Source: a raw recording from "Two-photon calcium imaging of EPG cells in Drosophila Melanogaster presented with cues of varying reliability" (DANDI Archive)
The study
The authors image EPG neurons, the head-direction (compass) cells of the Drosophila central complex, in head-fixed flies walking on an air-supported ball. They ask how the reliability of cues (a visual stripe, wind) shapes the head-direction signal, and how cues are combined and learned.

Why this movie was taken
It is one recording of many, not chosen for what it shows. Adult female, fly 30, 60D05/GCaMP7f. A bright stripe rotates around the fly in open loop, independent of its turns; stripe speed, direction and position are not in the file. EPG neurons are imaged in the protocerebral bridge, which runs across the frame; each half maps the full circle of directions. GCaMP7f brightens with calcium, a proxy for activity. Top panel: fluorescence. Bottom panel: rise above each pixel's 20th percentile in the clip; leftover brain movement also shows there. Two-photon, mean of 12 planes, so depth is lost; 2 volumes averaged per frame, 138 frames, 0 to 29.88 s (about 0.22 s per frame). Motion-corrected, smoothed, rotated, possibly mirrored; scale not recorded. Ball heading (cumulative degrees): 0 until 3 s, -108 at 7 s, -228 at 12 s, -295 at 16 s, then between about -239 and -341 until 27 s.

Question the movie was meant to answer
Where in the bridge is EPG activity, and does it change in position or strength while the stripe rotates and the fly turns?

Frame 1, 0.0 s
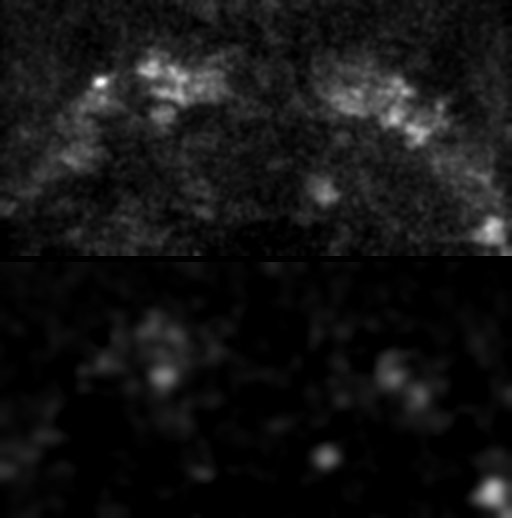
EPG neurons carry the fly's sense of direction. From other work, each receives input in a wedge of the ellipsoid body and sends its axon to one bridge glomerulus. Recurrent excitation and broad inhibition confine firing to a local "bump", which appears once in each half of the bridge because each half maps the full circle. Self-motion signals normally shift the bump as the fly turns, while visual ring neurons, whose inhibitory synapses onto EPGs are plastic, anchor it to landmarks. Here the stripe moves regardless of the fly's turns, so the experiment asks which cue the compass follows.

The ball heading has not yet changed, so turning should contribute little now. EPG arbors outline both arms of the bridge, but their resting brightness is uneven, so the rise above baseline is the better guide to activity. It is modest and patchy: one patch lies in the middle-to-medial part of one half, another about midway along the other, probably the paired bumps. A stronger spot sits past that second half's lateral end, clear of the arm, so it is more likely a labelled cell body or neurite than active bridge terminals. The other isolated spots off the arms are probably similar, brought into view by a small difference in depth; one frame cannot establish a heading.

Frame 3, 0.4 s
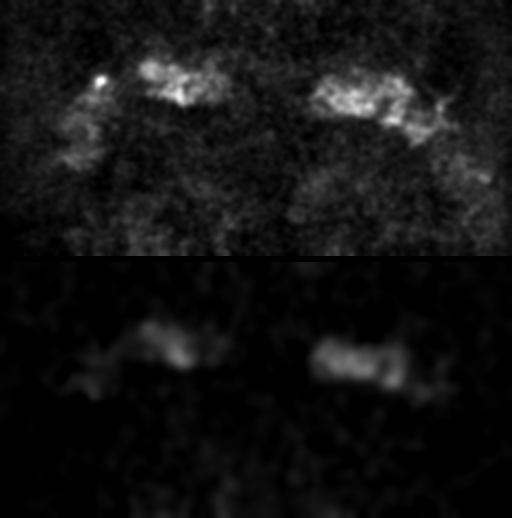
EPG activity now forms a clearer pair of bumps, one in each half of the bridge. In one half, the calcium rise fills the medial-to-middle glomeruli; in the other, it is weaker and centred in the middle-to-medial part. The spot past the lateral end and the other isolated off-arm spots vanished within one frame as the arms changed outline, faster than GCaMP7f normally decays (half-decay about 0.28 s in fly visual neurons [PMC10060165]). The same spots also mark the first frame of another recording from this fly, so the first volumes of a scan were probably taken at a slightly different depth, and that frame is a poor baseline for activity.

Between the two later frames, the stronger bump loses some of its medial peak and spreads laterally, while its partner fades laterally and strengthens medially. Both changes run the same way across the bridge, as expected from other work when a single heading estimate shifts. With the ball heading still at zero, the stripe could be pulling the compass by changing ring-neuron inhibition, but one step this small could also be spontaneous drift.

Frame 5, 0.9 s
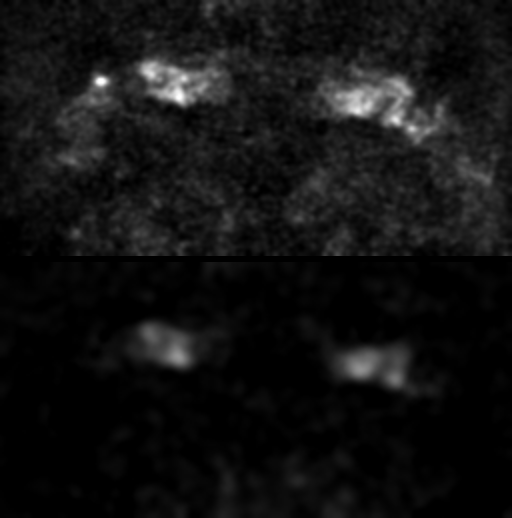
The EPG network is concentrating its activity into narrower, better-matched bumps. In the previously stronger half, the most medial glomeruli lose most of their calcium rise by 0.7 s and stay low, leaving the peak in the middle of the arm. In the other half, the weak flanks fade while the core brightens, so the two bumps are now nearly equal in strength. The surrounding arbor keeps its outline as that medial edge dims, which favours falling activity over tissue movement.

The trimming nudges both centres the same way across the bridge, but neither bump clearly recruits new glomeruli ahead of it. That makes sharpening a better description than travel, and weakens the earlier suggestion that the stripe was pulling the compass. Broad inhibition is probably silencing the flanks while recurrent excitation sustains the core. Ball heading is still zero, so turning is unlikely to drive the change; changing stripe input or spontaneous settling remain possible.

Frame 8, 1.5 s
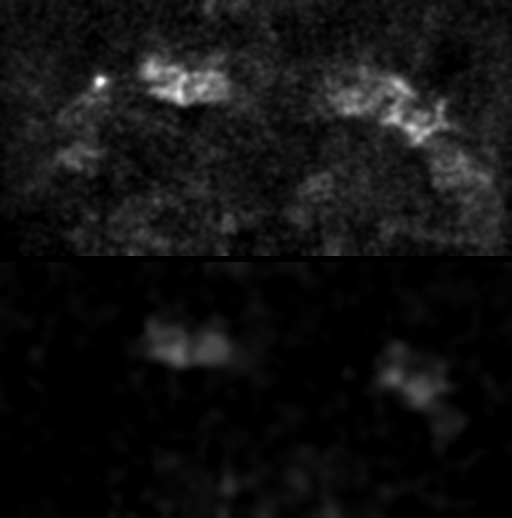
The EPG bump is now travelling: activity moves medially in one half and laterally in the other, the same direction across the bridge, as expected when one heading estimate shifts. Both halves recruit glomeruli ahead of the old peaks by 1.1 s. By 1.5 s the medial glomeruli of the laterally moving half have lost nearly all their rise and a faint patch has appeared farther out. Its partner lags, with new medial activity beside a persisting older peak.

The resting arbor outline stays put, so tissue movement is unlikely. The earlier trimming, which I called sharpening, now looks like the start of this shift.

With ball heading still zero, turning is an unlikely cause, and pull by the rotating stripe regains weight: changing ring-neuron inhibition probably releases EPGs ahead and suppresses those behind. Without stripe position, spontaneous drift remains possible. Both bumps also dim, perhaps because activity is handed between neurons faster than calcium accumulates, or because drive has weakened.

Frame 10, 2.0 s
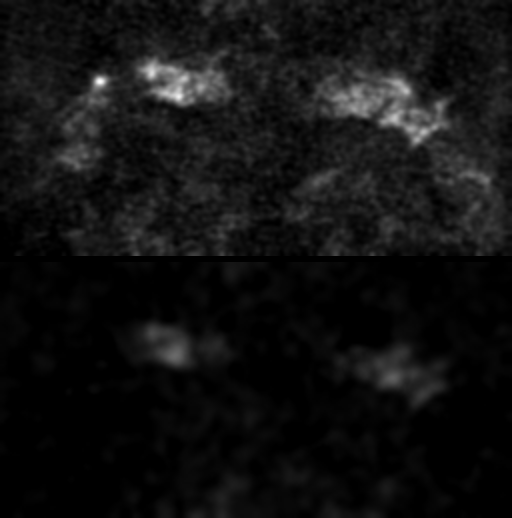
The EPG bump has reversed, moving back across the bridge toward its earlier position. In the half where activity had been spreading medially, the newly recruited medial glomeruli lose most of their calcium rise while the older mid-arm peak persists. In the other half, the faint outer patch nearly disappears by 1.7 s; by 2.0 s the lateral part of the bump has dimmed and more medial glomeruli are active again. Most of the shift falls in the last frame interval.

The matched reversal again fits one heading estimate shared by both halves, since EPGs for the same direction should gain or lose drive together. The main arbors stay in place, although a small depth shift could contribute to the outer arms' changes.

With ball heading still zero, turning remains unlikely. A stripe rotating steadily one way would not readily explain a back-and-forth shift, so my earlier case for stripe pull weakens; spontaneous wandering of a weakly anchored bump is now at least as plausible.

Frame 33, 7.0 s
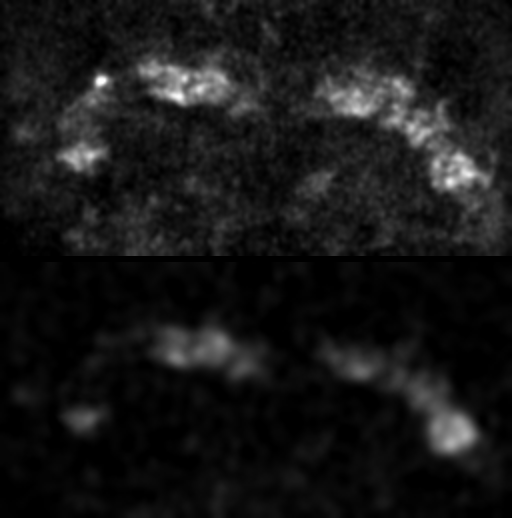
The EPG bump is now stronger and makes its first clear full lap of the compass, in about 2 s. Until about 4.8 s it only swings: one half's medial glomeruli brighten at 2.2 and 4.1 s, and activity moves laterally after each, but the lateral ends stay almost dark and the mid-arm glomeruli never go quiet. From 5.0 s activity runs laterally in one half and medially in the other. By 5.5 s the first half's outermost glomeruli dominate, and the other half's lateral end lights up. By 5.9 s the first half has re-entered medially, and by 7.0 s its lateral end is bright again. This wrap-around is what a ring of directions mapped onto each half predicts. Both halves are broadly active at 7.0 s, probably as fading calcium overlaps newly recruited neurons.

The swings recur about every 1.9 s, beginning while the ball is still, and the ball turns only 108° from 3 to 7 s, so turning at normal gain cannot explain this rhythm or the lap. The rotating stripe probably tugs the bump part-way at first, then drags it fully round through shifting ring-neuron inhibition. The brightening begins near 4 s, about when the ball starts turning; in other flies bump amplitude rises with rotational speed [PMC9729112], so movement may have helped.

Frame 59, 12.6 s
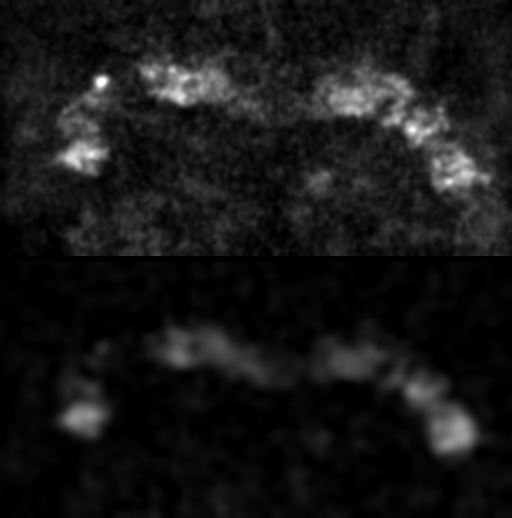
The EPG bump is still circling the compass the same way as before, and a lap again takes about 2 s. In the brighter half, activity leaves the medial-to-middle glomeruli for the lateral end by 10.9 s, re-enters medially by 11.8 s and reaches the lateral end again at 12.6 s, while its dimmer partner wraps from medial to lateral end and then moves inward.

Travel is uneven: the bump holds a compact, bright position from 11.8 to 12.4 s, then hops in one frame. During that hop both halves look broad and dim, as at 7.0 s, supporting calcium overlap between old and newly recruited neurons rather than a lasting loss of confinement.

The ball turns only about 24° per second on average, so self-motion would need roughly eightfold gain, making that explanation less likely than I allowed. Stripe-driven ring-neuron inhibition probably pulls the bump, while recurrent excitation may hold it until the pull wins; uneven visual mapping could also produce the pauses.

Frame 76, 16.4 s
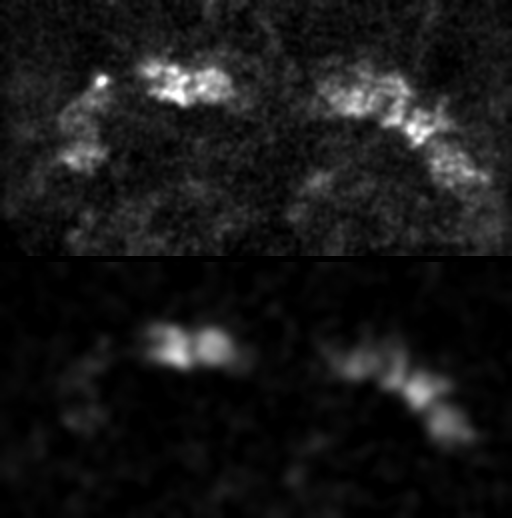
The EPG compass is still circling the same way at about 2 s per lap, the state of the tissue being much as at 12.6 s. At 15.0 s activity sits at both lateral ends of the bridge and near the midline. These three patches need not mean three headings: in each half the end glomeruli encode neighbouring directions, so one bump is crossing the wrap-around.

The ball turned only about 17° per second between 12 and 16 s, slower than before, yet the lap has not lengthened noticeably. That further weakens self-motion as the driver and favours an outside pull, probably the stripe, though its position is unknown.

In the half whose bump runs medial to lateral, activity hops from the medial-to-middle glomeruli to the lateral end between 14.4 and 14.6 s. It then dwells there, and after 15.9 s makes the same crossing gradually, with an intermediate glomerulus brightest at 16.4 s. The hop is therefore not a fixed gap in the map; the balance between visual pull and recurrent holding probably varies from lap to lap.

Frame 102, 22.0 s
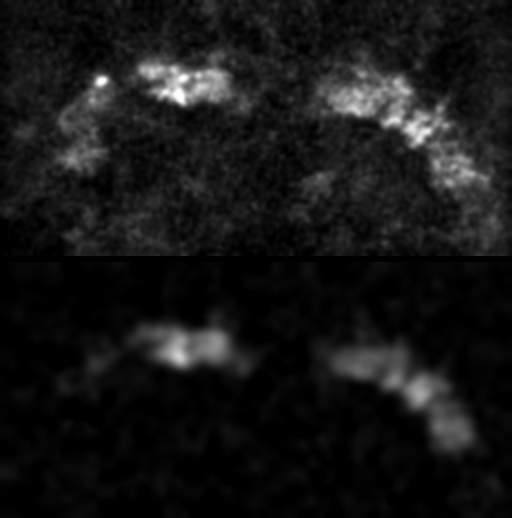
The EPG bump keeps circling the compass in the same direction, and its state is little changed. The lap from 20.1 s takes just under 2 s, although ball heading has only wandered within about 65° since 16 s. Turning with no sustained net rotation cannot drive continued one-way laps at any fixed gain, so this is the strongest evidence yet for an outside pull, probably the stripe acting through ring-neuron inhibition.

In the half whose bump runs medial to lateral, activity dwells brightly at the lateral end from 20.3 to 20.7 s and in the medial-to-middle glomeruli from 21.2 to 21.6 s, with broader, dimmer transitions between. These dwell sites match those of earlier laps, which favours uneven visual mapping or preferred network positions. I earlier attributed hop differences to a varying balance of pull and holding, but the crossings at 20.1–20.3 and 21.8–22.0 s suggest sampling every 0.22 s could explain much of that variation.

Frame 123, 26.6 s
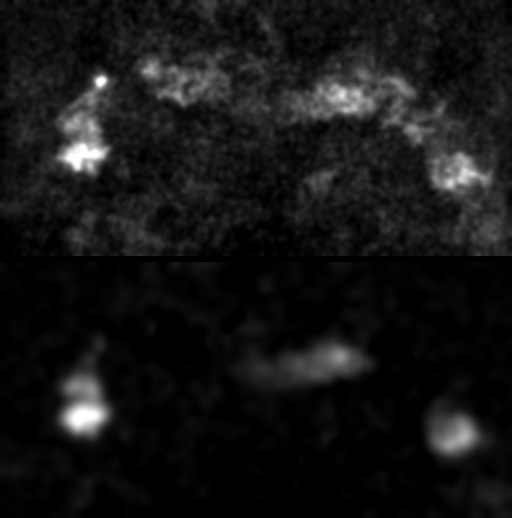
The EPG bump is still circling the same way at just under 2 s per lap (24.6 to about 26.5 s), while ball heading shows no sustained turn, so the outside-pull reading stands. The dwell sites recur: in the half running medial to lateral, activity is compact and strong medially at 25.1–25.3 s and at the lateral end at 26.2–26.4 s. Such strong peaks this late show no obvious rundown.

Between those sites, intermediate glomeruli that were nearly dark at 25.3 s light up by 25.7 and 26.0 s. The network therefore recruits the directions in between; calcium overlap of two distant sites cannot alone explain the broad, dim phase.

Twice, at 24.6 and 26.4 s, the other half's lateral end lights together with dim glomeruli beside the midline, and this half's bright medial group follows one frame later. In published bridge maps, one half's outermost EPG glomerulus is assigned the same angle as the other's innermost [PMC10881393]. The two halves are therefore probably wrapping together, and the apparent stagger arises because the innermost glomeruli are faint.

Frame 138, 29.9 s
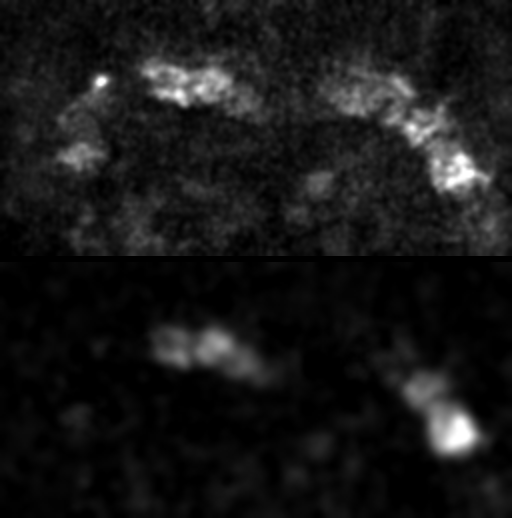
The EPG bump completes another lap in the same direction in about 2 s, returning by 29.9 s almost to its 27.9–28.1 s pattern. Ball heading is not given after 27 s, so this lap cannot itself test turning, but its unchanged period fits the outside pull inferred earlier.

In the half running medial to lateral, activity dwells at the lateral end until 28.4 s, dims, and by 28.8 s is compact medially, with the old site nearly dark. Broad inhibition probably silences the old direction as recurrent excitation builds the new one. The old site's signal falls over two frames (about 0.4 s), not much faster than GCaMP7f itself decays (half-decay about 0.28 s in fly visual neurons [PMC10060165]), so lingering calcium probably still fills part of each crossing. From 29.2 to 29.9 s the glomeruli light up in sequence outward, so the bump also passes through intermediate directions.

The other half again lights its lateral end at 28.4 s along with faint glomeruli at the midline, so both halves wrap as one heading estimate. Peaks remain strong, with no sign of rundown. Stripe position is still needed to confirm the driver.

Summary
EPG neurons hold one heading estimate as a calcium bump repeated in both halves of the bridge. Probably, recurrent excitation sustains it, broad inhibition confines it, and visual ring neurons position it. The first frame differs in depth, as in other recordings' first frames. From 0.4 s a weak pair of bumps moves medially in one half and laterally in the other until 1.5 s, then swings back by about 2.0–2.2 s, and repeats this by 4.1 s. In these swings the mid-arm glomeruli never go quiet and the lateral ends brighten only about a tenth as much as later, so the bump does not complete a lap. Activity strengthens from about 4 s, and from 5.0 s the bump circles one way to 29.9 s, with strong end-site activity (7.0, 29.9 s), broad transitions (22.0 s) and no rundown. One medial site lights up 16 times, about every 1.9 s, in the same rhythm during the swings and the laps. The period holds while the ball is still, turning or wandering, so an outside pull, probably the stripe, paces the compass: it tugs the bump part-way at first and carries it fully round later.

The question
Position is answered clearly. EPG activity lies in both bridge arms as paired bumps, confined to part of each arm until about 5 s, then crossing each half and wrapping around, as sequences ending at 7.0, 12.6, 22.0 and 29.9 s show. Strength is answered partly: the bump brightens from about 4 to 6 s, then varies between laps, but uneven resting fluorescence and the per-pixel baseline limit comparison between sites. The cause is also answered only in part. Regular pulses beginning with ball heading at zero, and unchanged timing during later turning, argue against self-motion as the driver. This fly's wind-only recording has no such rhythm. Without stripe position, the movie cannot prove visual locking or measure its lag.

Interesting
1. The bump's pace ignores turning. Six laps from 5.1 to 16.3 s, with about 270° of net turn, take 1.87 s each; the next seven, with little net turn up to 27 s, take 1.91 s. At normal gain, turning should add or remove about three-quarters of a lap. Another fly's bump (rec_15982066) keeps a 1.93-s period whether it stands or turns. Vision probably overrides self-motion (fairly confident if stripe speed was constant). Test: compare bump and stripe phase, then darken the arena.

2. Activity strengthens, and full laps begin, as the ball starts turning (2° by 4 s, 18° by 5 s). In rec_15982066, bump strength falls to about a third while the ball is nearly still and recovers when turning resumes near 15 s. In other flies, bump amplitude rises with rotational speed [PMC9729112]. Movement or arousal may raise EPG gain, letting the bump follow the stripe fully (moderate confidence for strength, low for following); plasticity of the visual mapping is also possible. Test: align many recordings to walking onset, and separately to stripe onset in resting flies.

3. The bump dwells repeatedly in medial and lateral-end glomeruli, crossing between them dimly. This could reflect uneven ring-neuron mapping or preferred network positions (moderate confidence; uneven labelling could contribute). Test: image faster, reverse and slow the stripe, and shift its starting position; network-preferred sites should stay fixed.

